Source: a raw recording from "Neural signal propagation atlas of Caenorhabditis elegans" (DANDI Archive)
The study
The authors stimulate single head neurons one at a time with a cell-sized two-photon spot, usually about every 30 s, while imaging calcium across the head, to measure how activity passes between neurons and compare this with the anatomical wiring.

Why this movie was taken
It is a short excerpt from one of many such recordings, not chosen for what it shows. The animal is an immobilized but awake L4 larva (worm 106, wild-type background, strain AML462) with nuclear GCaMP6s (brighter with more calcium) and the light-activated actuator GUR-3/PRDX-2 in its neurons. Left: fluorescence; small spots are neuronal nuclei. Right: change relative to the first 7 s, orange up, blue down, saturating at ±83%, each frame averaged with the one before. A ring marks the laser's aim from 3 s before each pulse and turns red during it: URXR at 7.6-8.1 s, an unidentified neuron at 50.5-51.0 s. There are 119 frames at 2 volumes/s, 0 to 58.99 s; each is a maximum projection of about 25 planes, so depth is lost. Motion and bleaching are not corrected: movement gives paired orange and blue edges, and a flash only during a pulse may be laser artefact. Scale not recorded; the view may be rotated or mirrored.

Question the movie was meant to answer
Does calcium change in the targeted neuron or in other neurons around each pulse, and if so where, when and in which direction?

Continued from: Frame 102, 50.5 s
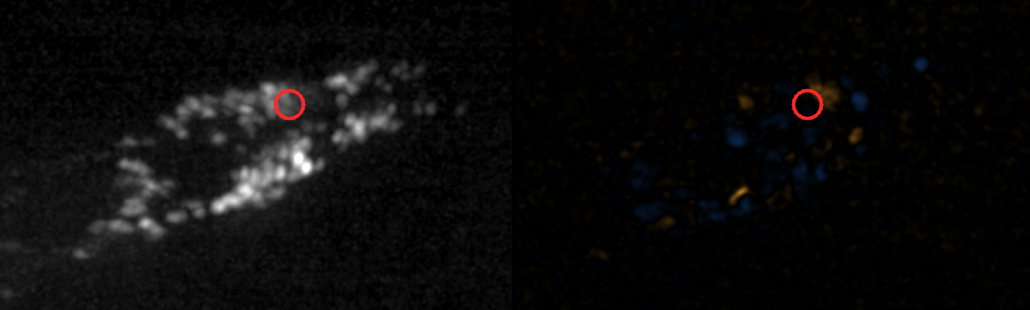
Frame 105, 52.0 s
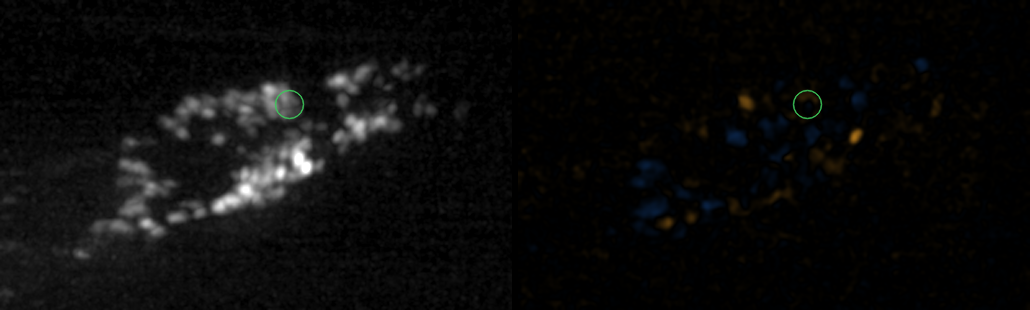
The targeted neuron begins to gain calcium, about 1.5 s after its pulse began: its nucleus is roughly 30% brighter at 52.0 s, several times its earlier flicker. In the change image, which averages in the previous volume, this is only a faint arc, so one more volume is needed to call it lasting. The hazy patch beside it peaks at 51.0 s, drops to about half at 51.5 s, as averaging alone would leave, and is gone by 52.0 s. Nuclear GCaMP6s clears more slowly, which supports stray laser light for the haze.

In the small cluster, the nucleus that became active before the pulse strengthens a little from 51.5 s, and the raised nucleus in the dimmer flank also keeps growing. Both rises began before the pulse, so they are probably ongoing activity; the pulse may have boosted them, but that is unproven.

The brighter flank's crescent vanishes by 51.0 s, as a brief twitch would. By 52.0 s, streaky increases along that flank and deeper, mixed changes in the far-end group suggest renewed slight movement. The isolated nucleus stays below reference.

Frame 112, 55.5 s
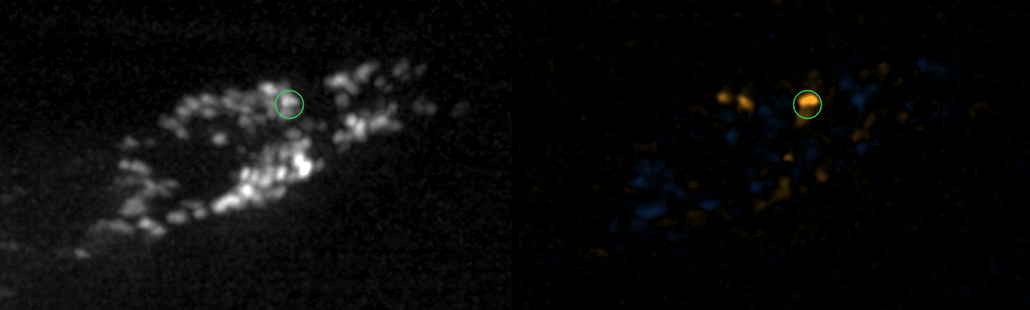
The targeted neuron is now clearly gaining calcium, the clearest response to a pulse in this movie. Its nucleus climbs from 30% above rest at 52.0 s to more than double by 53.5 s and then holds. This build-up over about 1.5 s, after the laser went off and without a matching decrease, fits GUR-3/PRDX-2 depolarizing the cell and calcium accumulating in its nucleus, rather than laser light or movement. It is faster and larger than URXR's rise, so cells differ in how strongly they are driven or how well calcium shows.

In the same flank, a neighbour farther from the gap begins to rise about 53 s, a second after the target, and is about 80% brighter by 55.5 s. It could be recruited by the target, but spontaneous activity remains possible. The nucleus beside it, already rising before the pulse, stays raised.

In the small cluster, the nucleus active before the pulse fades, while the gap-facing one that was raised between 14 and 38 s starts to rise again at about 55 s. The isolated nucleus returns partway toward reference, but other decreases shrink too, so depth sampling may contribute.

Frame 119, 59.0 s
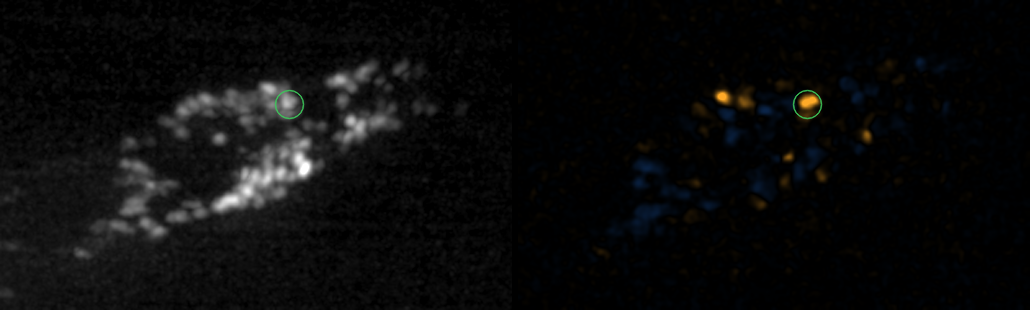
The targeted neuron holds its high calcium to the end of the movie, about 8 s after the laser went off. In fluorescence, where it is not saturated, it has stayed level since 53.5 s, so it is at a plateau, not still rising. Slow activator shut-off, sustained firing or slow calcium clearance could each prolong it; other targeted neurons in this dataset also stay raised for 10 s or more.

In the same flank, the neighbour farther from the gap nearly triples by about 57-58 s, then eases slightly, while the nucleus beside it, active before the pulse, stays moderately raised. The neighbour is compact and in place, and its rise follows the target's by about a second, making it the best candidate follower, but one pulse cannot exclude spontaneous activity.

Other cells repeat an earlier pattern. The small cluster's gap-facing nucleus and the brighter flank's compact nucleus rise again, and the dimmer-flank nucleus that lost signal between 16 and 38 s falls again by about a third, although the riser beside it stays quiet. This partly resembles the opposed state seen after the first pulse. It could be triggered by the pulse or recur on its own. A further nucleus near URXR also rises, from about the time of the pulse. The isolated nucleus lies below reference again.

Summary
Head neurons use calcium entry when they depolarize and pass activity through synapses, gap junctions and neuropeptides; nuclear GCaMP6s reports this with delay. The network was quiet until about 8.5 s. At 9.0 s the tissue around the pharynx was drawn inward for about 1 to 1.5 s, probably by muscle; shorter twitches followed at 17.0, 25.0 and 50.0 s without a pulse. With the first, calcium rose in an isolated nucleus beside the pharynx-like oval, its neighbour and nuclei at the small cluster's tip, then faded over about 10 s or more. URXR rose slowly from about 10 s. From about 14 s neurons in both flanks and the small cluster climbed together while a few others dimmed, one by more than half; both groups returned by about 40 s. After the second pulse, the target rose from 52.0 s, more than doubled by 53.5 s and stayed level to the end. One flank neighbour followed.

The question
The movie answers partly. The second target answers clearly: its calcium built up after the laser went off and lasted. The brief haze beside it at 50.5-51.5 s was probably laser light.

URXR probably responded, slowly and weakly: it averaged about 20% above baseline at 10-12 s, about 40% at 13-16 s, stayed raised to about 32 s and returned by about 36 s. Other stimulated neurons in this dataset also build up over several seconds. But about one in ten nuclei rose as much over the same seconds, so one pulse cannot exclude coincidence.

Other neurons rose near 9.0 s with a movement that later recurred unprompted, and from about 14 s as a group. Real decreases probably occurred too, in cells that dimmed in place and recovered, so neither bleaching nor displacement explains them well. After the second pulse, a same-flank neighbour rose from about 53 s. With one pulse per target, propagation remains unproven.

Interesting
1. The isolated nucleus, its neighbour and the small cluster's tip rose together around the first movement, although far apart, and the neighbour began one volume before the movement was visible. They might share motor or sensory signals; if the pair are pharyngeal neurons, they could help drive the contraction. Against this, they did not rise with the later, shorter twitches. Confidence is fairly high for calcium, low for the link. Test: identify the cells, track nuclei in 3D with a calcium-independent marker, and image muscle simultaneously.

2. Two groups of neurons changed in opposite directions for about 25 s after the first pulse, and part of the pattern began again near 55 s. This could be a spontaneous switch of motor state, as opposed AVA and RME activity is elsewhere [PMC13661047], or a state set off by the pulses. Confidence is moderate for the opposed changes, low for their cause. Test: identify the cells and compare many pulses with sham periods.

3. The second target reached a plateau within about 3 s of its pulse and held it for at least 5 s, and a neighbour rose about a second later. This could reflect slow actuator shut-off, slow clearance or recurrent excitation. Confidence is high for the target's persistence, low for its mechanism and the link. Test: repeat pulses, compare cytoplasmic and nuclear calcium, and use transmission mutants such as unc-13 and unc-31.

